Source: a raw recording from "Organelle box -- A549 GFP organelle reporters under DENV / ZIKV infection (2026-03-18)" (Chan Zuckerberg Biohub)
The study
Live A549 human lung adenocarcinoma cells, each well carrying one GFP-tagged organelle marker (MAP4, TOMM70, VPS35, ATG101, ATP1B3 or RAB11A), were imaged in 3D every 6 h on a spinning-disk confocal in two uninfected wells, a Dengue-virus well and a Zika-virus well per marker.

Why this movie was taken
It is one of 8 fields from Zika well D5 with the ATP1B3 marker, part of a systematic collection; it was not chosen for what it shows and may be uneventful. Comparison fields are Dengue (C5) and uninfected (A5, B5). Left panel: GFP-tagged ATP1B3, a plasma membrane marker, as a maximum projection that may not span the whole cell depth. Right panel: the same field in label-free phase reconstructed from brightfield, one plane. 0.353 µm per pixel. Four frames, at 0, 6, 12 and 18 h after the first; filming began a few hours after virus was added, exact delay and dose not given. No channel reports which cells are infected. Fluorescence is shown at fixed contrast with gamma 0.7, and the brightest parts can saturate; bleaching, drift and focus are uncorrected. Cells can move, divide or detach unseen between frames.

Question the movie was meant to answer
In a Zika-virus-exposed well, do the distribution and brightness of ATP1B3-GFP, and the shape and number of cells, change over 18 h, and if so how?

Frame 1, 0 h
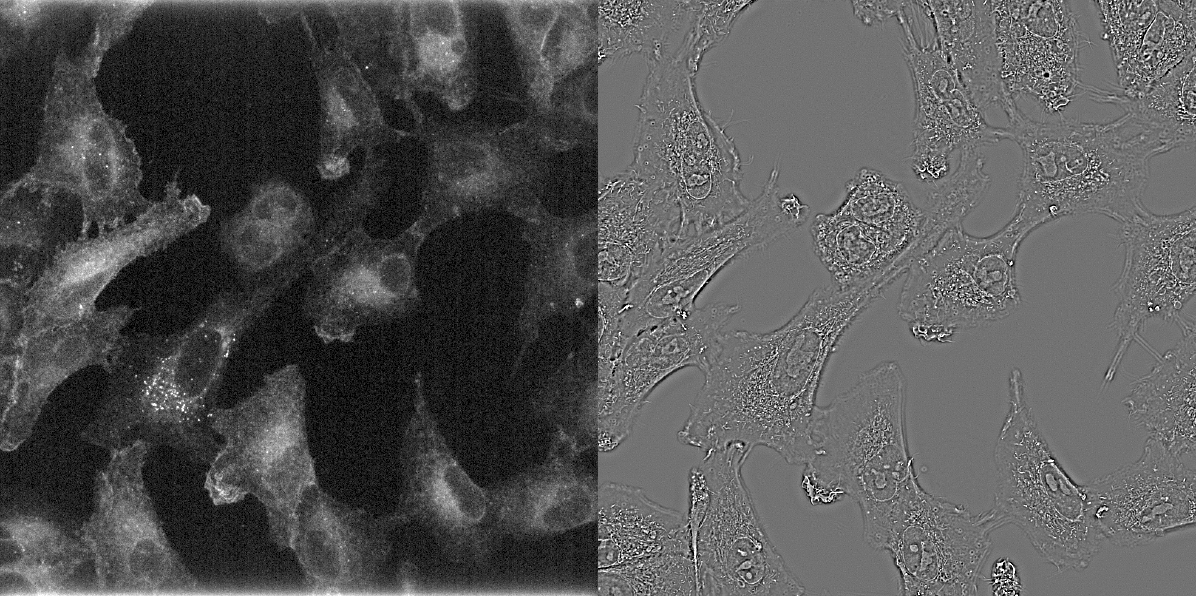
These A549 lung cells carry GFP on ATP1B3, the β3 subunit of the Na,K-ATPase. In general, β subunits fold with the catalytic α subunit in the ER and escort it through the Golgi to the cell surface. There the pump exports three Na⁺ and imports two K⁺ per ATP, sustaining membrane potential and cell volume. Zika virus enters by endocytosis and replicates on remodelled ER membranes, so infection could affect pump synthesis, delivery or turnover, or the cell's shape and survival.

At this point the cells look largely healthy. They are subconfluent, flat and well attached, with clear nuclei and nucleoli in phase. ATP1B3 marks thin edges, spiky protrusions and ruffled tips, where folded membrane stacks up in projection. It also glows around dark nuclei, probably from ER and Golgi pools plus membrane overlying the thick cell centre. Expression varies between neighbours. One broad, dim cell holds a cluster of bright puncta beside its nucleus, likely endosomes or lysosomes, though nothing links them to virus. A compact pair of nuclei nearby may be two recently divided daughters or one binucleate cell. A few small granular bodies could be debris or ruffled cell ends. No cell shows clear cytopathic change, but infection status is unknown and early infection could look like this.

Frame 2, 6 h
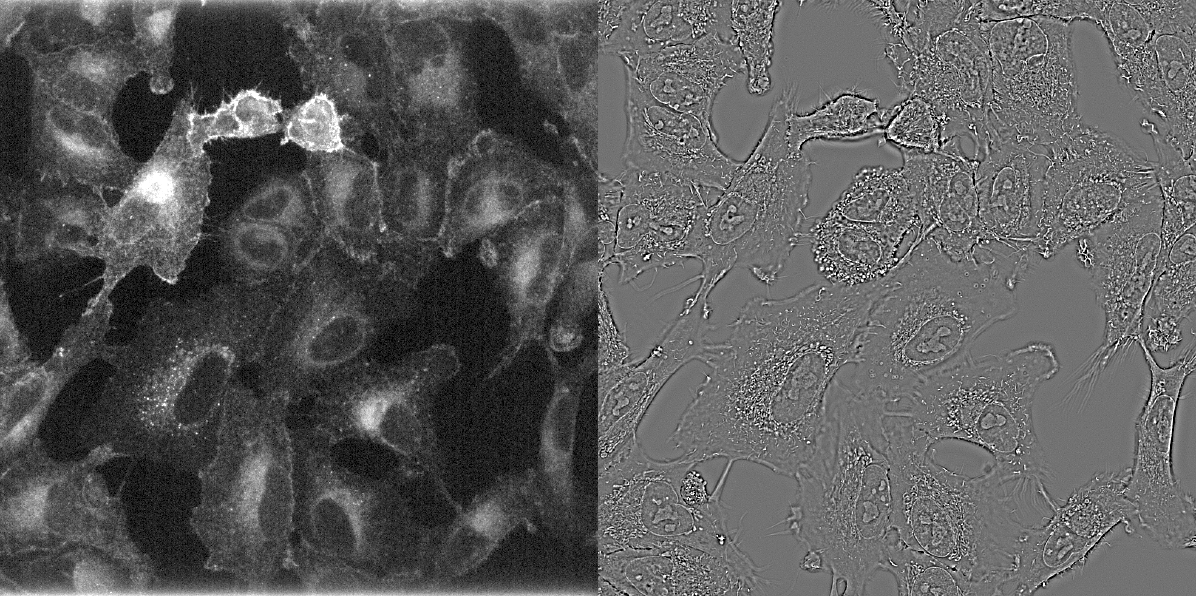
Over these six hours the cells spread and rearranged into a more continuous layer, their cover rising from about 60% to 83% of the field, and most stayed flat with clear nuclei, so there is no field-wide cytopathic effect. The gaps narrowed through migration, spreading and possibly division.

The striking change is two small, compact, spiky cells with intense ATP1B3 at their edges. Contracted cells stack more membrane per projected area, so the brightness need not mean more pump. Sisters respreading after mitosis, high expressers that migrated in, or retracting stressed cells would all fit; compact, spiky pairs also occur in uninfected wells. Their flat neighbour has a bright juxtanuclear patch, probably Golgi or recycling ATP1B3.

The broad cell has replaced its long extension with a wide, thin lamella. Its puncta are somewhat dimmer, but similar in spread around the nucleus, so the endosomal or lysosomal pool has persisted rather than dispersed; focus could explain the dimming. The compact pair remains together, with ATP1B3 now ringing each nucleus. A dim strip separates the rings but no clear membrane line does, so two closely apposed cells and one binucleate cell both still fit. The rings probably mark ER, but do not establish Zika remodelling.

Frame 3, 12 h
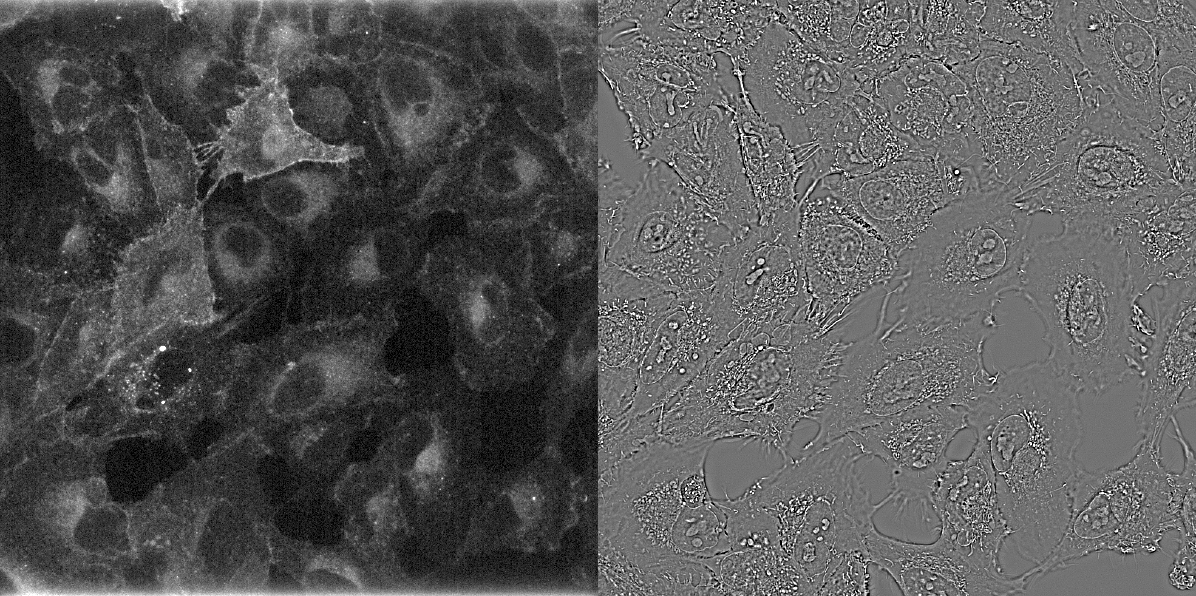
The layer has closed further: cells migrated and spread into the upper gaps, leaving scattered openings below, and most remain flat with clear nuclei. Through most of the field ATP1B3 has dimmed across the cell, by about a quarter from its 6 h level, while in several cells the perinuclear signal stands out as a compact patch on one side of the nucleus. Golgi, recycling endosomes or gathered ER could each form such a patch.

Neither intensely bright compact cell remains in that form. A spread, triangular cell nearby, probably one of them, now carries ATP1B3 along its edges and on thin fibres reaching toward a neighbour. Spreading would unfold stacked membrane and dim the signal without pump loss, so reversible rounding fits better than terminal retraction. The other compact cell cannot be followed confidently.

The flat neighbour, if correctly matched, has lost its intense patch, opposite to the general trend; dispersal, thinning or focus could explain it. The broad cell's puncta persist and now include a few much larger, brighter ones, possibly endosomes or lysosomes gathering cargo. The paired nuclei have apparently moved apart into separate cell bodies, so two cells, possibly sisters, now seem likelier than one binucleate cell. None of this specifically indicates Zika infection.

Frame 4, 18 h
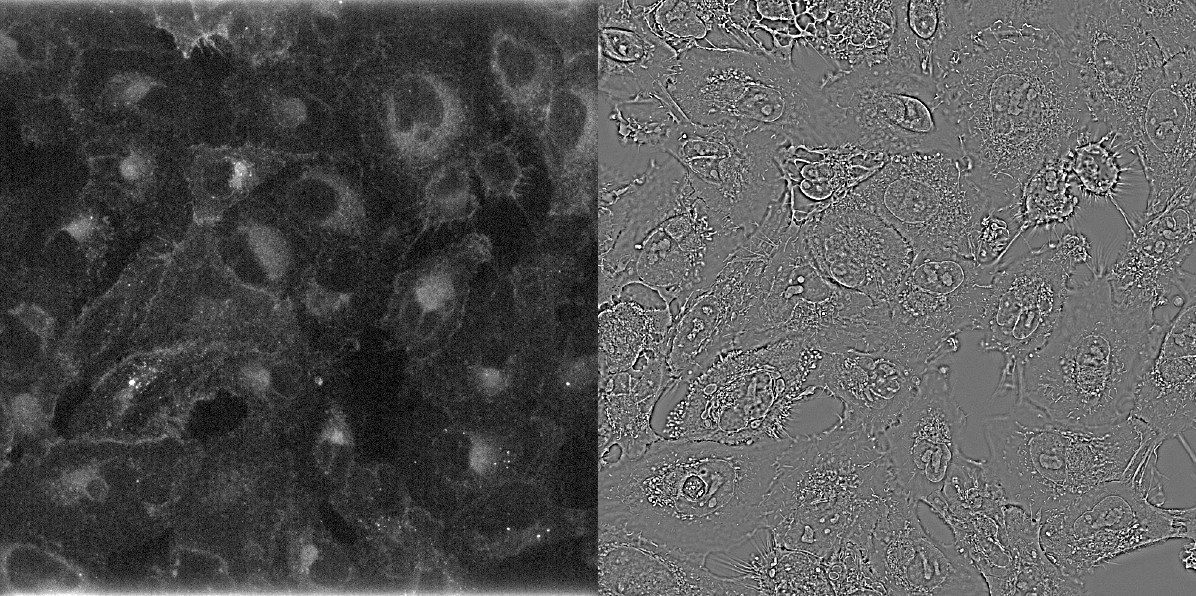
ATP1B3 has dimmed again throughout the layer, to a little over half its 6 h level within the cells, with faint edges and compact patches beside many nuclei. Uninfected fields fill in too, yet keep nearly steady signal and broad perinuclear glow, so crowding or routine bleaching is a weak explanation; reduced pump synthesis or altered traffic is possible. Most cells stay flat with clear nuclei and there is no field-wide loss of cells. That does not exclude infection, since RIG-I-competent A549 cells kept their confluency for six days after low-dose Zika (PMC7349056).

The bright triangular cell is no longer recognisable. Near its old position sits a cell with faint borders and an intense, granular juxtanuclear patch pressed against its nucleus. If it is the same cell, surface ATP1B3 may have been internalised or its new supply reduced; otherwise this is a neighbour. Two adjacent cells have newly become compact and spiky, trailing retraction fibres. Respreading sisters or stressed, retracting cells would fit.

Phase shows coarse, ridged or vacuole-like texture in several cells, including the patch-bearing one and a bright, spiky cell at the field's upper border. Zika can cause ER-derived vacuoles (PMC6971992), but contraction can look alike. The broad cell's region still holds fewer puncta. Without an infection marker no individual cell's change can be assigned to Zika.

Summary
These A549 cells carry GFP on ATP1B3, which in general escorts the Na,K-ATPase catalytic subunit from the ER through the Golgi to the surface, where the pump maintains ion gradients and cell volume. At 0 h the cells were subconfluent, with ATP1B3 on edges and ruffles and in broad perinuclear pools. By 6 h they had spread into gaps, and two compact, spiky cells shone intensely, probably because folded membrane stacked up in projection. By 12 h the layer was nearly continuous; neither cell kept that form, and a bright spread triangular cell, probably one of them, suggested reversible rounding. The closely paired nuclei apparently separated into two cells. From 12 to 18 h ATP1B3 dimmed throughout the layer and many cells showed compact juxtanuclear patches, while most stayed attached with clear nuclei. Two other cells were contracted at 18 h, and several had coarse or vacuole-like texture. Migration, growth and traffic explain much of this, but the fading and patches differ from the uninfected fields.

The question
Yes, with the cause unproven. ATP1B3 signal within cells rose slightly to 6 h, then fell by about 44% by 18 h; a second field of this well fell by about 42%. Three uninfected fields, from two wells, stayed within about 8%, and a Dengue field fell by about 20%. One uninfected field became equally crowded without fading, so confluence or ordinary bleaching is unlikely to be the whole cause, though well-to-well differences, flattening and focus remain. Edges faded along with the rest of the cell, so selective removal from the surface is not shown. The perinuclear pool became slightly more compact, its half-brightness radius going from about 6.4 to 5.3 µm, while in uninfected fields it stayed about the same or broadened. Cells covered about 60, 83, 87 and 90% of the field, and visible nuclei rose from roughly 22 to 35, by division or migration. There was no widespread cell loss. Compact cell pairs also occur without virus, but coarse phase texture increased in both Zika fields and not in the uninfected ones. This suggests a response in the virus-exposed well; one well and no infection marker cannot prove Zika caused it.

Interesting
1. Many cells at 18 h hold compact juxtanuclear ATP1B3, sometimes indenting the nucleus, while the rest of the cell is faint. Flaviviruses repress host translation, with one Zika strain doing so by 18 h in liver cells (PMC5225315), and Zika gathers ER and cytoskeleton around the nucleus (PMC10766649). Less pump synthesis with a remaining Golgi, endosomal or gathered ER pool would fit. I am fairly confident of the fading and patches, but not of the cause. Surface biotinylation, pulse labelling, and Golgi, ER and viral NS3 staining would test it.

2. The broad cell's region contains ATP1B3 puncta in every frame, similarly spread at 0 and 6 h, with a few much brighter ones at 12 h and fewer overall at 18 h. They may be a lasting endosomal or lysosomal pool. I am moderately sure, since identity at 18 h is uncertain. LAMP1 labelling and minute-scale tracking would help.

3. A granular body about 8 µm across lies beside a nucleus in the lower-left cells at 6, 12 and 18 h. At 12 and 18 h a thin ATP1B3 rim encloses a dimmer core, as expected if a cell had engulfed a neighbour's remains in a membrane-bound vacuole. My confidence is moderate, because the body could still be pressed into the cell from above and six-hour gaps leave its identity open. Frequent 3D imaging with a pH-sensitive dye would distinguish these.

